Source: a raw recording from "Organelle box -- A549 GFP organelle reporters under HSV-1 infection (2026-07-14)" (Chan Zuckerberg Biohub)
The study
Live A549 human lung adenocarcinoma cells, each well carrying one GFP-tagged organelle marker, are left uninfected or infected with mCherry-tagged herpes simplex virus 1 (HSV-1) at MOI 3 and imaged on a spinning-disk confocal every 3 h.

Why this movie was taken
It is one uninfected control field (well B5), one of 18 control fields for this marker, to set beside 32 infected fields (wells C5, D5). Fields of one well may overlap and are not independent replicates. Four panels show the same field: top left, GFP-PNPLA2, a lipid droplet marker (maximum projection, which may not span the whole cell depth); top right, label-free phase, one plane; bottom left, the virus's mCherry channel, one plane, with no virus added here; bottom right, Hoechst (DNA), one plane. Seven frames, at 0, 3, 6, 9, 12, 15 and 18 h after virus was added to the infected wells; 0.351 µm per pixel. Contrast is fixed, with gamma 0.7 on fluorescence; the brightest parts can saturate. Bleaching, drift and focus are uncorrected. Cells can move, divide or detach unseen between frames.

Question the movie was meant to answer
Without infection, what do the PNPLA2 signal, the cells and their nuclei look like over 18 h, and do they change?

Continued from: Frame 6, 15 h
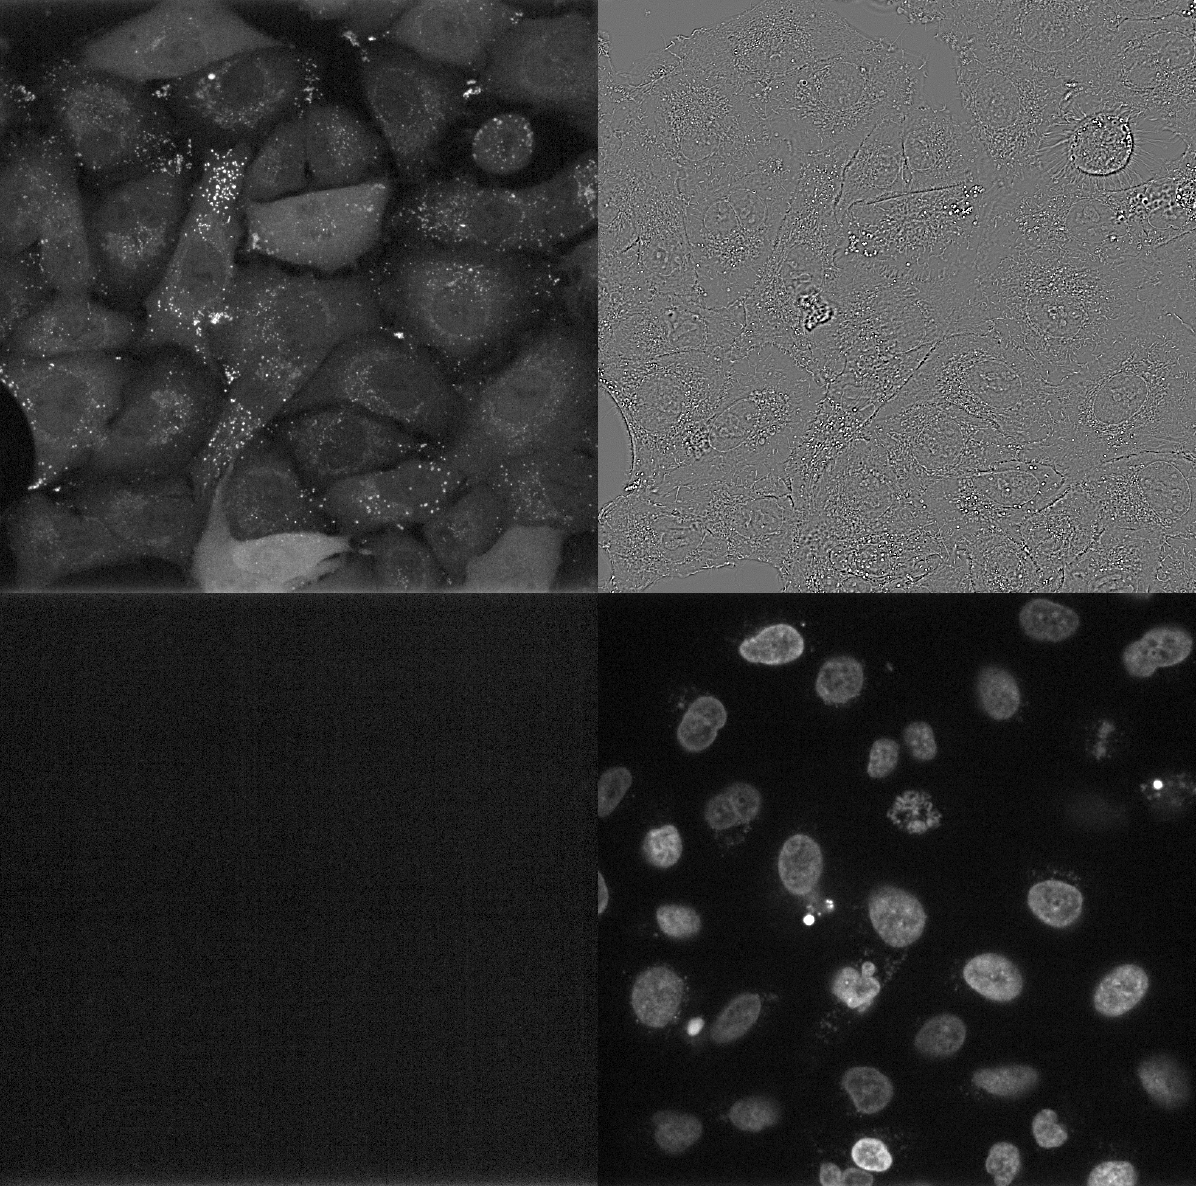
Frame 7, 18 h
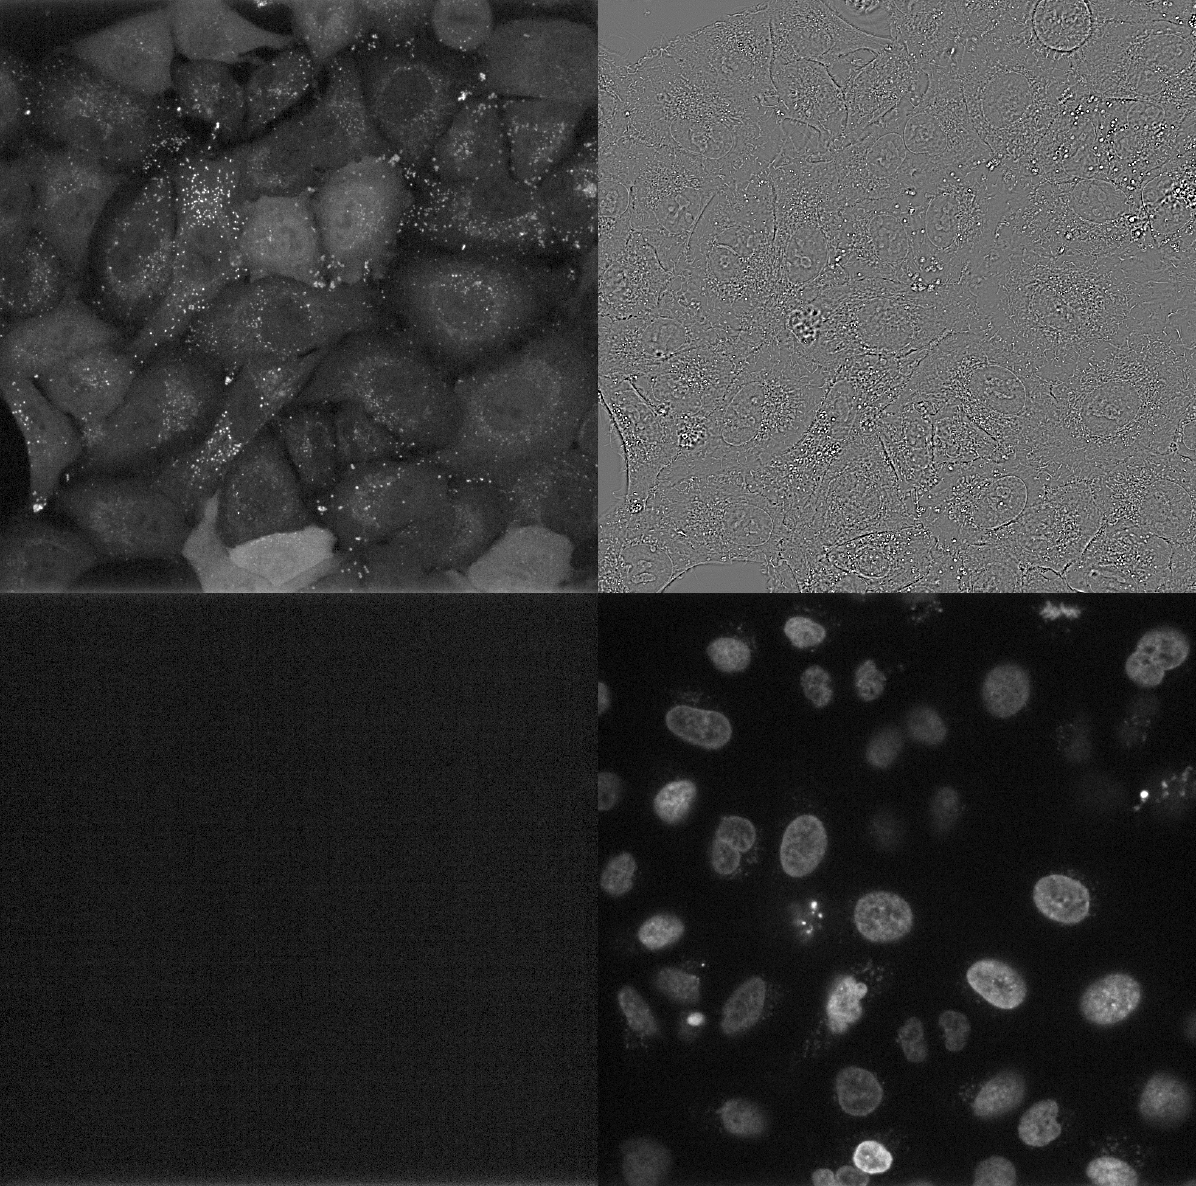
The uninfected cells are still proliferating as the movie ends. Both cells caught in mitosis at 15 h have divided. The central one is now two adjoining cells with decondensed nuclei, dim because they probably lie outside the Hoechst plane. Both daughters are about a tenth brighter in diffuse PNPLA2 than the mother at 15 h, though together they cover about the same area, so greater thickness or high inherited expression may contribute. The upper-right daughters have flattened with their puncta. At the top edge, another cell has rounded up with an edge-on metaphase plate. Paired smaller nuclei replacing single ones in about four other places suggest further unseen divisions, and visible nuclei have risen from about 32 at 12 h to about 44.

In the presumed engulfing cell, the dense DNA ball has given way to several small dots and the PNPLA2-bright clump is gone, though the vesicular phase mass persists, consistent with corpse digestion, though focus could contribute to the DNA change. Over 18 h the cells crowd, and their PNPLA2 signal weakens across the field: bright puncta are about half as many as at 0 h and the diffuse pool about a third dimmer. Division, lobed nuclei, occasional death and this fading all occur without detectable mCherry, so none alone would indicate HSV-1.

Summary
A549 cells hold neutral lipid in droplets, and PNPLA2 begins its release by cutting triglyceride. GFP-PNPLA2 shows where this lipase sits, in puncta that are probably droplets and in a diffuse pool, but not its activity.

At 0 h the cells formed loose islands over roughly 70% of the field. They crawled, spread and divided until about 90% was covered at 18 h. One rounded cell died with fragmented DNA by 3 h. By 6 h a neighbour covered its remains and had probably engulfed them; the debris was still changing at 18 h.

The right-edge cell was in telophase at 9 h, and its daughters had re-spread by 12 h. At 15 h one cell was in metaphase and another in prophase or prometaphase; by 18 h both had divided and another had rounded up in metaphase. Paired nuclei suggest further unseen divisions, mostly after 12 h, when visible nuclei rose from about 32 to 44. PNPLA2 puncta persisted through division, while bright puncta became about half as many.

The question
Largely answered for this field. Without infection, most cells stay adherent, with interphase nuclei and PNPLA2 puncta in nearly every cell from 0 to 18 h. They become more crowded through division, perhaps also immigration. Occasional death and lobed nuclei belong to the baseline, and mCherry stays at background.

The PNPLA2 signal does change. From 0 to 18 h bright puncta fall about 50% and the diffuse pool about 30%, most of it by 9 h. Three other control fields, two from another well, lose 50 to 57% of their bright puncta, so the fading is not peculiar to this field. Total signal falls only about 13% here and does not fall in two other controls with open substrate, so dilution over spreading, dividing cells fits better than bleaching alone. Puncta do not broaden, which argues against worsening focus; real droplet loss remains possible. One infected field lost about 85% of its bright puncta by 15 h, against 51 to 58% in these four controls, while its cells shrank and rounded. Any viral effect must be judged against this falling baseline.

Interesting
1. Cells with the brightest diffuse PNPLA2, such as the persistent one at the bottom edge, often show few distinct puncta (6 to 18 h). Excess lipase may consume droplets, as overexpressed ATGL-GFP shrinks them in HeLa cells (PMC3138737), or diffuse signal may hide them. Low confidence. Test: neutral-lipid dye against GFP level, with catalytically dead PNPLA2 or the human ATGL inhibitor NG-497 (PMC9011347).

2. The presumed engulfing cell keeps coarse puncta at its ends at 15 and 18 h. It was already among the most puncta-rich cells at 0 h, before the neighbour died, so no lipid from the corpse is needed to explain them. Uptake is moderately likely; lipid transfer is speculative. Test: feed apoptotic cells with labelled fatty acids and a pH-sensitive dye, imaging in 3D.

3. One central nucleus, blurred and uneven at 3 and 6 h, was clearly lobed at 9 h and stayed so to 18 h. An unseen failed mitosis or nuclear-envelope weakness could cause this. The lasting lobed shape is fairly certain, its start and cause unknown. Test: image histone and lamin markers every few minutes, then measure DNA content.

